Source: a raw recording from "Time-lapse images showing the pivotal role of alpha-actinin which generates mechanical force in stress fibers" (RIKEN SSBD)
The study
The authors reduce the actin crosslinker alpha-actinin in mouse C2C12 myoblasts with an shRNA against all four isoforms and compare them with cells expressing a non-targeting shRNA. The collection holds confocal time-lapse of stress fibers, FRAP of GFP-actin, and migration movies on glass or 2.3 kPa polyacrylamide gel.

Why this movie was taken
It is one of several control (non-targeting shRNA, "NT") recordings for the single-cell migration assay, for comparison with knockdown cells. Cells were seeded sparsely on fibronectin-coated glass and grown overnight. Grey is phase contrast (Nikon BioStation IM, 37 C, 5% CO2); there is no fluorescence. One panel, 25 frames, 10 min apart, 0 to 240 min; 0.441 µm per pixel, field 353 x 265 µm. No stimulus or drug is recorded. Seven focal planes 2 µm apart were taken, but only the sharpest overall is shown. Contrast is fixed, so bright halos can clip; there is no drift or background correction. Whole-field brightness changes are probably instrumental, and stationary blurred rings or shading probably optical or out of focus (inferred).

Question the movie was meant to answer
How do control myoblasts on glass move and change shape over four hours, as a reference for knockdown cells?

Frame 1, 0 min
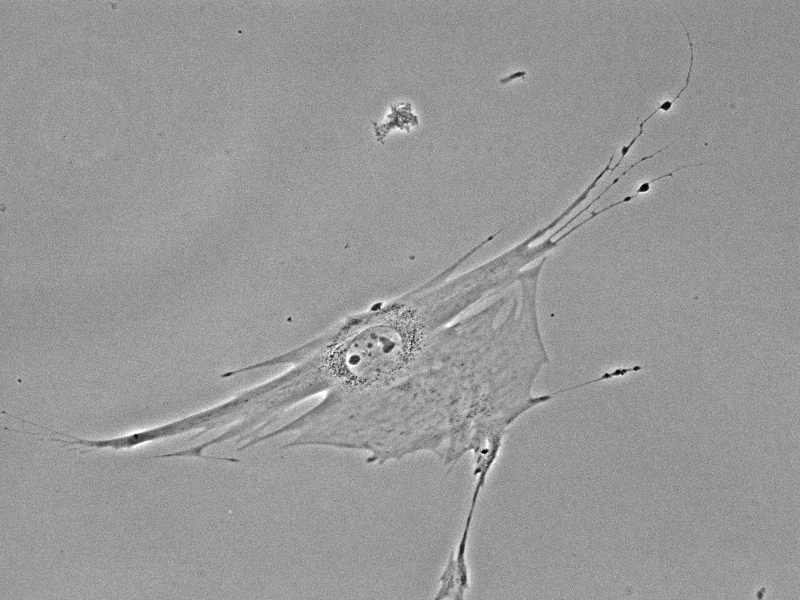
A C2C12 myoblast, a muscle precursor, crawls by pushing its edge out with actin polymerization, gripping fibronectin through integrin adhesions, and pulling with myosin II on stress fibers. Alpha-actinin crosslinks actin in those bundles and links them to adhesions, so it helps determine how tension builds and how the rear lets go. This control cell keeps its alpha-actinin, and the movie asks how such a cell moves and reshapes on rigid glass.

The cell is now widely spread and under tension between several anchorages. It is stretched along one long axis, and on one flank a thin, broad sheet extends with inwardly curved edges between pointed corners, the shape expected when contractile edge bundles pull between discrete adhesions. Beaded, branching threads trail from one end and finer ones from the other; they are probably retraction fibers, left where the cell withdrew while its adhesions held. The nucleus, with dense nucleoli, sits on the long axis amid granules that are probably vesicles and mitochondria. A narrow strand runs from the sheet's corner to a flared piece at the field edge, either a neighbour in contact or this cell's own tail. The broad sheet is a candidate front, but one frame cannot show direction.

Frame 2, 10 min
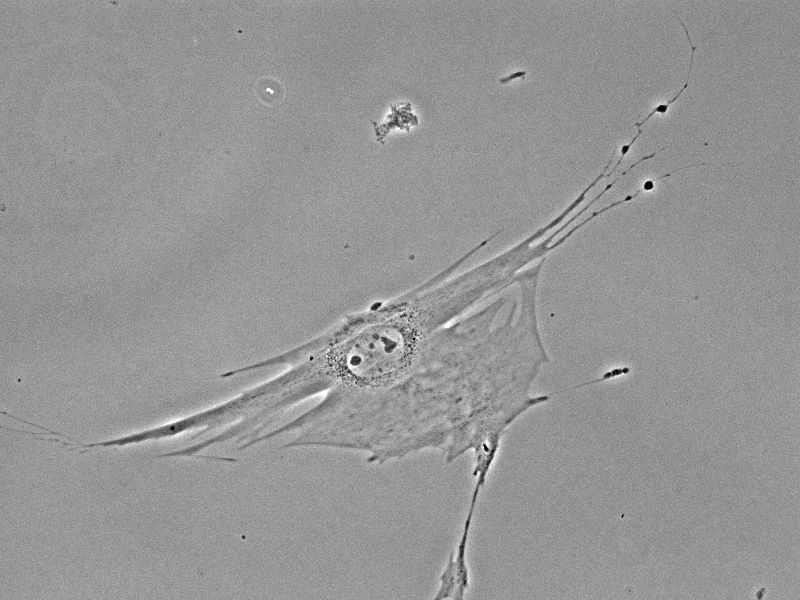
The cell is holding its position, with the pull of its contractile bundles probably balanced by adhesions. The nucleus, the sheet's concave edges and the main pointed corners barely move in 10 minutes, so the sheet still gives no sign of being an advancing front.

The thin extensions change more. On the sheet's side, the beaded thread has shortened by about 4 µm at its far end and its beads have drawn together, while its link to the corner survives only as a faint line. Its outer attachment is probably yielding as the thread is drained and stretched thin. In the forked tail, one bead has rounded up while the threads stay in place, perhaps as membrane tension gathers cytoplasm into swellings.

The opposite tail is already draining. Its thick part has pulled back by about 4 µm at the tip, and a dense swelling within it has shifted about 16 µm toward the nucleus together with the dense granule it surrounds. Granule and cytoplasm moving together at about 1.6 µm/min point to bulk flow inside a still-anchored tail, probably squeezed or pulled inward by contraction, more than to transport of a single organelle.

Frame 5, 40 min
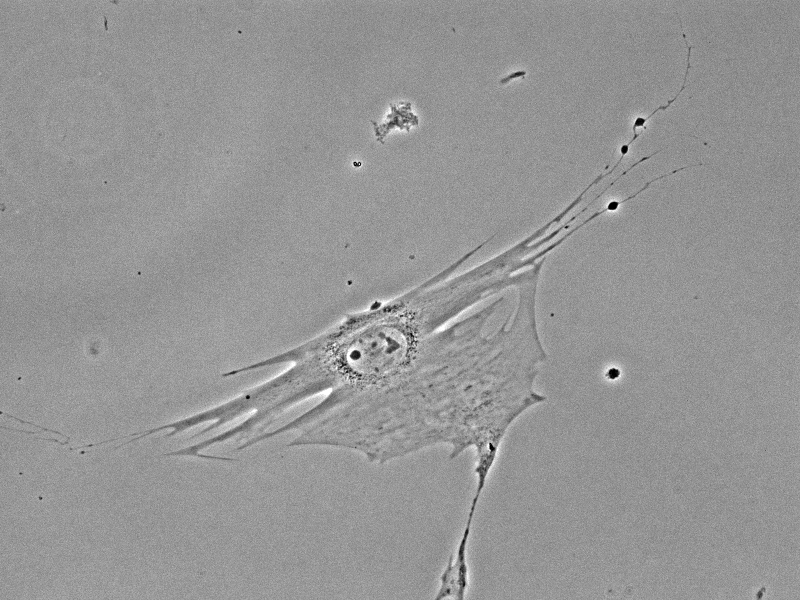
The cell is pulling cytoplasm out of both tails while its body stays anchored. The nucleus and main sheet corners barely shift, so this is pruning of extensions, not net migration. The thick tail opposite the fork empties mainly between 20 and 40 min, fastest from 20 to 30 min: the cytoplasm-filled part draws back about 31 µm over the whole interval and leaves a fine thread. Adhesions probably held the membrane while contraction emptied the tail. The dense granule, if the same one, travels inward another 36 µm, fastest as the tail empties (1.8 µm/min) and slowing to 0.4 µm/min when the draining slows. Its speed follows the flow, so bulk cytoplasmic movement probably carries much of it, alongside any active transport.

In the opposite fork, one bead waits until 20 min, then moves about 17 µm toward the cell, most of it in the first 10 minutes; another moves about 12 µm in growing steps, and a third stays put. Their threads persist, consistent with cytoplasm being reclaimed along attached fibers.

The sheet-side thread is gone by 20 min, and its outer piece then rounds into a compact fragment, probably severed, with no visible link to the cell.

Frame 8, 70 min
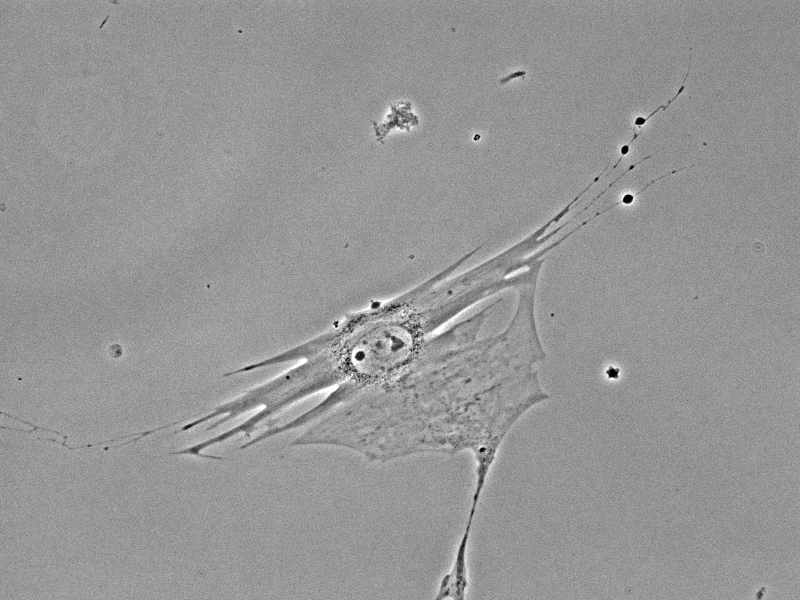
The cell is still pruning its extensions while its body stays anchored: the nucleus shifts only about 2 µm and the main sheet corners hold, so there is no real migration yet.

Reclaiming is uneven. In the fork, the outermost swelling slides about 24 µm inward along its thread, slightly faster in the last 10 minutes. The lower bead reverses, staying put until 50 min and then moving about 7 µm away from the cell. Its cell-side thread is now thin and beaded, so tension on that side has probably dropped and the outer anchor can pull the bead back. This weakens my reading that all the beads were being reclaimed; cytoplasm can also be stranded. In the opposite tail, the dense granule continues about 20 µm inward at a modest, variable pace, and the prong tips darken and thicken.

Inside the sheet, a strip dividing two cell-free windows has withdrawn and they have merged. Near the strand, a small marginal spike has gone and the edge is smoother, probably because a minor adhesion released and tension passed to the remaining anchors.

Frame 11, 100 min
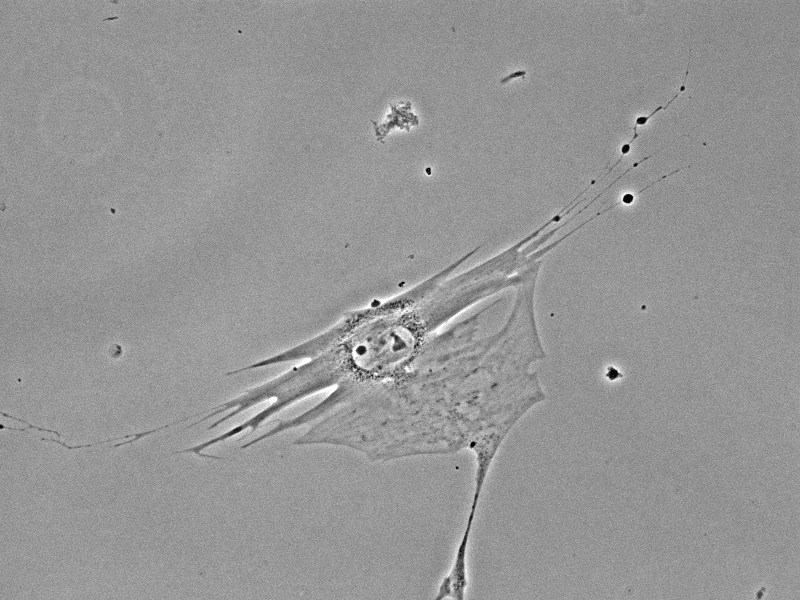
The cell is still taut and anchored: the nucleus moves no more than about 2 µm and the sheet's edge shifts only slightly, so there is again no net migration. Pruning has moved inward, from the outer threads to the roots of both tails.

In the fork, the outer swellings have almost stopped, including the one that had been sliding inward. Their threads persist, so the remaining cytoplasm may be stranded on fibers too thin to drain. Nearer the body, the prongs thin, the gaps between them deepen toward the cell, and a thickening condenses into a bead by 80 min and then stays put.

In the opposite tail, one prong's dark tip drains away and a neighbouring cell-free slit lengthens about 6 µm toward the nucleus, probably as the thin web between stiff actin-rich prongs withdraws. In the lower prong, cytoplasm leaves the forked foot at its tip and gathers into a swelling by 90 min, which slides about 6 µm toward the nucleus in the last 10 minutes while the foot stays attached. The prong therefore drains as the outer tail did, its anchor outlasting its contents. The dense granule advances about 5 µm by 80 min, then stalls short of the nucleus, as if the flow carrying it had died away or it had become caught.

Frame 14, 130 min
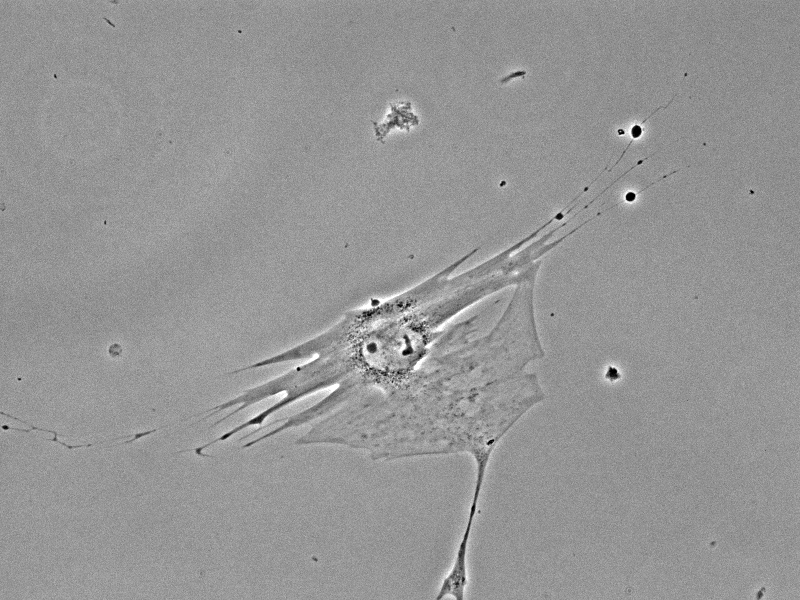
The cell shifts and turns its nucleus inside a body that stays anchored. The nucleus advances steadily toward the fork, about 4.5 µm in 30 minutes and faster than before, and the line through its two main nucleoli swings by about 12°, as if the nucleus were rotating. Actomyosin or microtubule forces probably do this. At the same time the sheet's inner margin sweeps about 4 µm into its cell-free window, and streaks behind it move in step, so the sheet's cytoskeleton is probably flowing toward the long axis and not only growing at the edge. The main outer corners hold, so this is internal rearrangement, not migration yet.

In the fork, three outer swellings become one: between 110 and 120 min the nearer one slides roughly 10 µm outward to meet its neighbour, while the small outermost one runs about 18 µm inward and joins them, and the product rounds up by 130 min. Membrane tension probably drives this, since joined beads have less surface; in model membrane tubes a jump in tension makes swellings that can move along the tube [PMC9950420]. The cytoplasm on these threads is not fixed in place, though it is not returning to the cell.

In the opposite tail, one slit deepens about 5 µm, the lower prong's swelling slides about 11 µm inward, and the link to the outer thread fades, either snapped or too thin to see. The dense granule there stays stalled.

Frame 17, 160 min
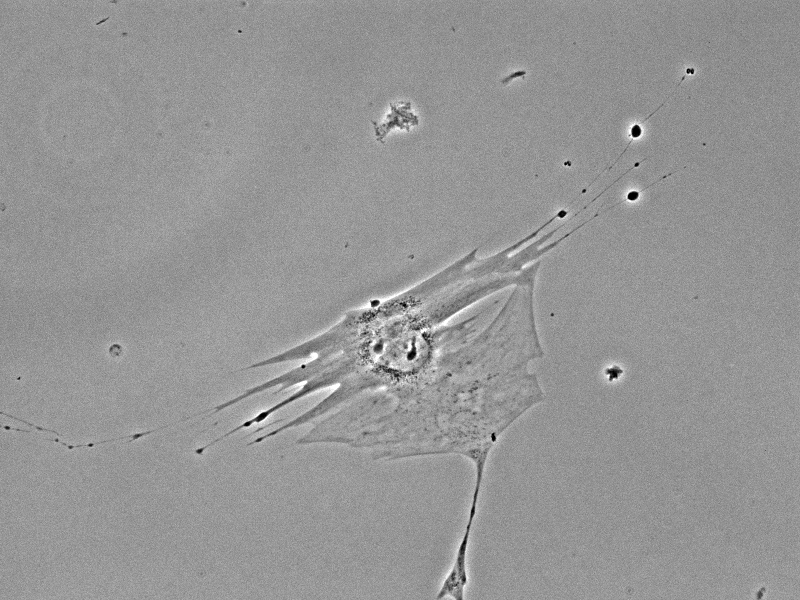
The cell is filling in one margin while it keeps draining its tail. On the flank opposite the broad sheet, membrane advances steadily into the notch between a pointed spike and the fork, moving its base about 17 µm in 30 minutes. Actin polymerization is probably extending a web between two anchored arms. It is the clearest sustained protrusion so far, and it runs toward the fork, as does the nucleus, which shifts another 2–3 µm and turns about 10° further. The sheet's inner margin creeps another 2 µm across its window, with the streaks behind it still in step. The main outer corners hold, so this is still reshaping rather than whole-cell migration. In other cells, rotation of the nucleus is likewise linked to slow, poorly directed movement [PMC6527386].

In the opposite tail, one slit deepens about 9 µm, the uppermost prong's tip retracts about 5 µm, and the lowest prong thins into a beaded thread, as if its cytoplasm were breaking up under membrane tension. In the prong above, the outer of two swellings slides about 11 µm inward until it touches the inner one, so cytoplasm is still being drawn toward the body. The dense granule creeps only 2 µm. A faint outer thread is again visible up to the cell, so this link had thinned and not broken.

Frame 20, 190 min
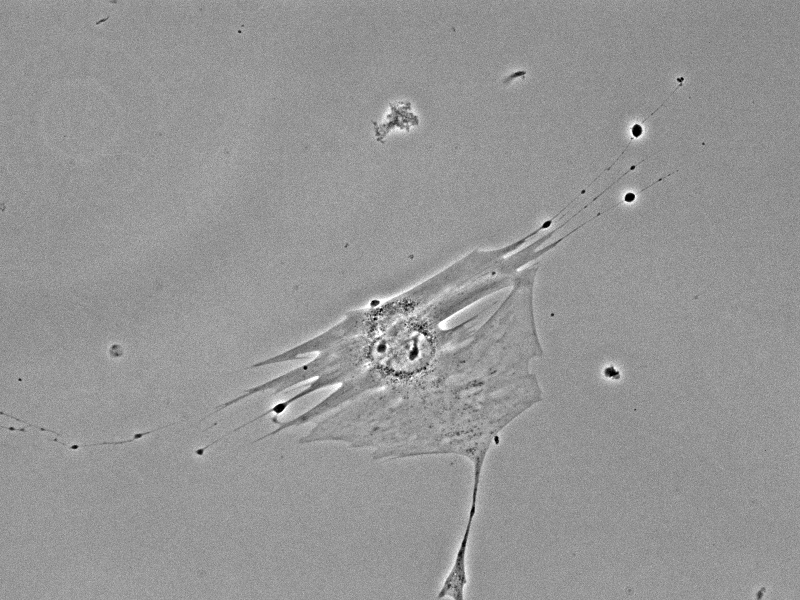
The cell has resumed gathering cytoplasm from its thinned processes, while its body and main sheet corners stay anchored. In the lower tail, two neighbouring swellings on the beaded prong fuse by 170 min, and the product then slides about 9 µm toward the nucleus. The next prong's tip swelling disappears by 180 min. At the fork, the bead parked near the root since about 80 min now moves about 8 µm inward, mostly in the last 10 minutes. Local tension or the force balance along the thread has probably changed, so stalled cytoplasm was not permanently trapped.

The web beside the fork finishes filling its notch by about 180 min, leaving the spike as a blunt shoulder. The sheet's cell-free window is being reshaped from two sides. Its sheet-side margin keeps sweeping in, another 2 µm, with the streaks behind it, as expected if the sheet's cytoskeleton flows toward the long axis. At its nuclear end the window widens and rounds between 180 and 190 min, probably as a thin membrane edge lets go. The nucleus has slowed, shifting only about 1 µm, and its turning has stopped.

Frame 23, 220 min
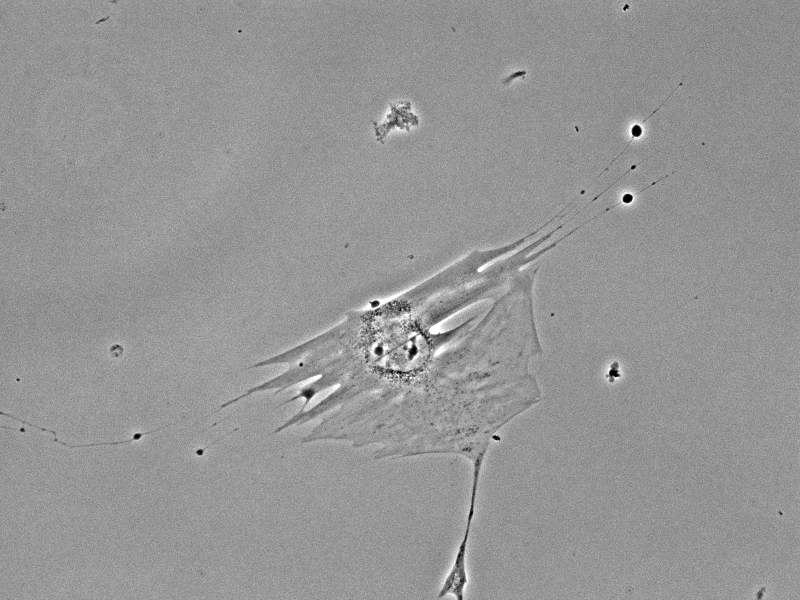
The cell recovers two stalled packets of cytoplasm while its body and main sheet corners stay anchored. The fork-root bead speeds up, sliding about 18 µm inward by 200 min and merging into the body by 210 min. In the opposite tail, the large swelling moves about 8 µm in the first 10 minutes, then slows. Its link to the outer bead is no longer visible, so losing that anchor probably freed it to recoil. By 220 min it has flattened, with arms toward neighbouring prongs, perhaps respreading. Farther out, one bead slides along its thread into another, so detached-looking cytoplasm still flows.

Webs between prongs are being redistributed. Membrane advances about 14 µm outward in the tail's uppermost slit, probably by actin-driven protrusion, while one fork slit deepens about 13 µm. The fork end of the sheet's window closes by about 10 µm. There the sheet's oblique margin sweeps about 2 µm sideways with the streaks behind it in step, so the gap is probably zipped shut largely by flow of the sheet toward the long axis, with some edge growth. The nucleus drifts back about 1 µm, so its earlier shift was not the start of sustained migration. A straight line now crosses it, possibly an overlying stress fiber or a nuclear fold.

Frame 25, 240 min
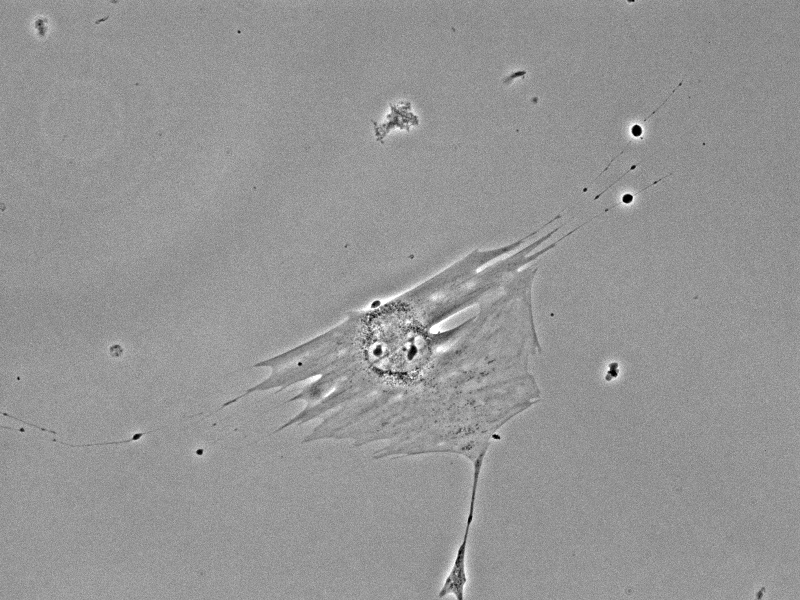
The cell is taking a stalled packet of cytoplasm back into its sheet while its body stays anchored. In the tail, the swelling between the prongs spreads and pales step by step until its outline blends with the surrounding web, supporting the respreading suggested at 220 min. Fresh adhesion and actin-driven spreading probably outweigh the tension that kept it rounded.

Nearby webs keep filling in, probably by protrusion between anchored arms: the margin in the tail's uppermost slit advances about 7 µm outward, and the fork end of the sheet's window closes steadily by about 6 µm. Farther out, the fork's middle thread loses its visible link to the cell and ends in a bead, while the large swellings stay put. It has probably snapped, though it may simply be too thin to see.

The nucleus is still. Over four hours this control cell pruned and patched its margin while its nucleus shifted only about 11 µm and no edge became a leading front, so it crawled very little; a single cell cannot represent all controls.

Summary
A spread myoblast balances actomyosin contraction against adhesions to fibronectin, so its shape depends on which anchors hold and where membrane advances. This control cell mostly withdrew its processes. One tail was already draining in the first 10 minutes, emptied fastest between 20 and 30 min and left a fine thread; to 100 min, withdrawal spread to the roots of both tails. Cytoplasm gathered into beads that slid, reversed, fused (three into one at 110–130 min) and sometimes rejoined the body (by 210 min). Other beads remained outside at 240 min. From about 130 min the cell also filled notches, probably by actin-driven protrusion: beside the fork by 180 min, then between tail prongs to 240 min. From about 100 to 220 min the sheet's inner margin swept about 10 µm across its window, with streaks behind it moving in step, probably as the sheet's cytoskeleton flowed toward the long axis. The broad sheet kept its main corners and never became an advancing front.

Small steps carried the nucleus about 11 µm toward the fork and sheet, fastest between 100 and 140 min, and it turned as it went. The cell became more compact as its tail shortened. Actin, myosin and adhesions were not imaged, so their roles are inferred.

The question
The movie answers the question partly. This control cell scarcely crawled: its nucleus moved about 11 µm net in four hours, below 3 µm/h, while the sheet's outer corners held or withdrew a few micrometres. The body shifted slightly through tail loss, without a leading edge advancing to match. Its shape changed much more, from long and forked to compact, with thin residual threads (0, 40 and 240 min). Its strand to the field-edge piece persisted and may have restrained it. It is at the slow end of the controls compared: three cells in two other control recordings moved their nuclei roughly 20, 36 and 41 µm in the same time, while two cells in a third rounded up and broke apart. One cell therefore cannot give the control population's speed, and without knockdown cells this movie cannot show what alpha-actinin contributes.

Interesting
1. Cytoplasm in beaded threads moves both ways, fuses, returns or remains outside. Membrane tension may drive the beading, as a tension jump does in model membrane tubes, whose swellings can also travel [PMC9950420], while anchors and thread continuity decide recovery. I am confident of the movements, less so of the mechanism. Membrane and cytoplasmic dyes, bead photobleaching and laser-cutting threads would test continuity and tension.

2. The nucleus moves toward the fork while the sheet's corners hold and the sheet's inner region sweeps toward the long axis. It may be recentring as the opposite tail shortens, or be pulled by the same cytoskeletal flow. The shift is clear, the cause uncertain. Track the nucleus and labelled actin against the cell outline after cutting a tail, with and without microtubule depolymerization, myosin inhibition or disruption of nucleus–cytoskeleton (LINC) links.

3. The nucleus turns: the line through its two main nucleoli swings about 30° between 0 and 160 min, mostly after 80 min, then about 10° back. Rotation is known in slow, less motile cells [PMC6527386]. Its long axis also shortens by roughly a tenth, and several smaller dense bodies fade from view around 110–130 min. Nucleoli may have fused, or tension on the nucleus changed, but tilt or focal plane could mimic both. I am fairly confident of the turn, not of the rest. Three-dimensional imaging of labelled nucleoli and lamina, with traction measurements, would tell.

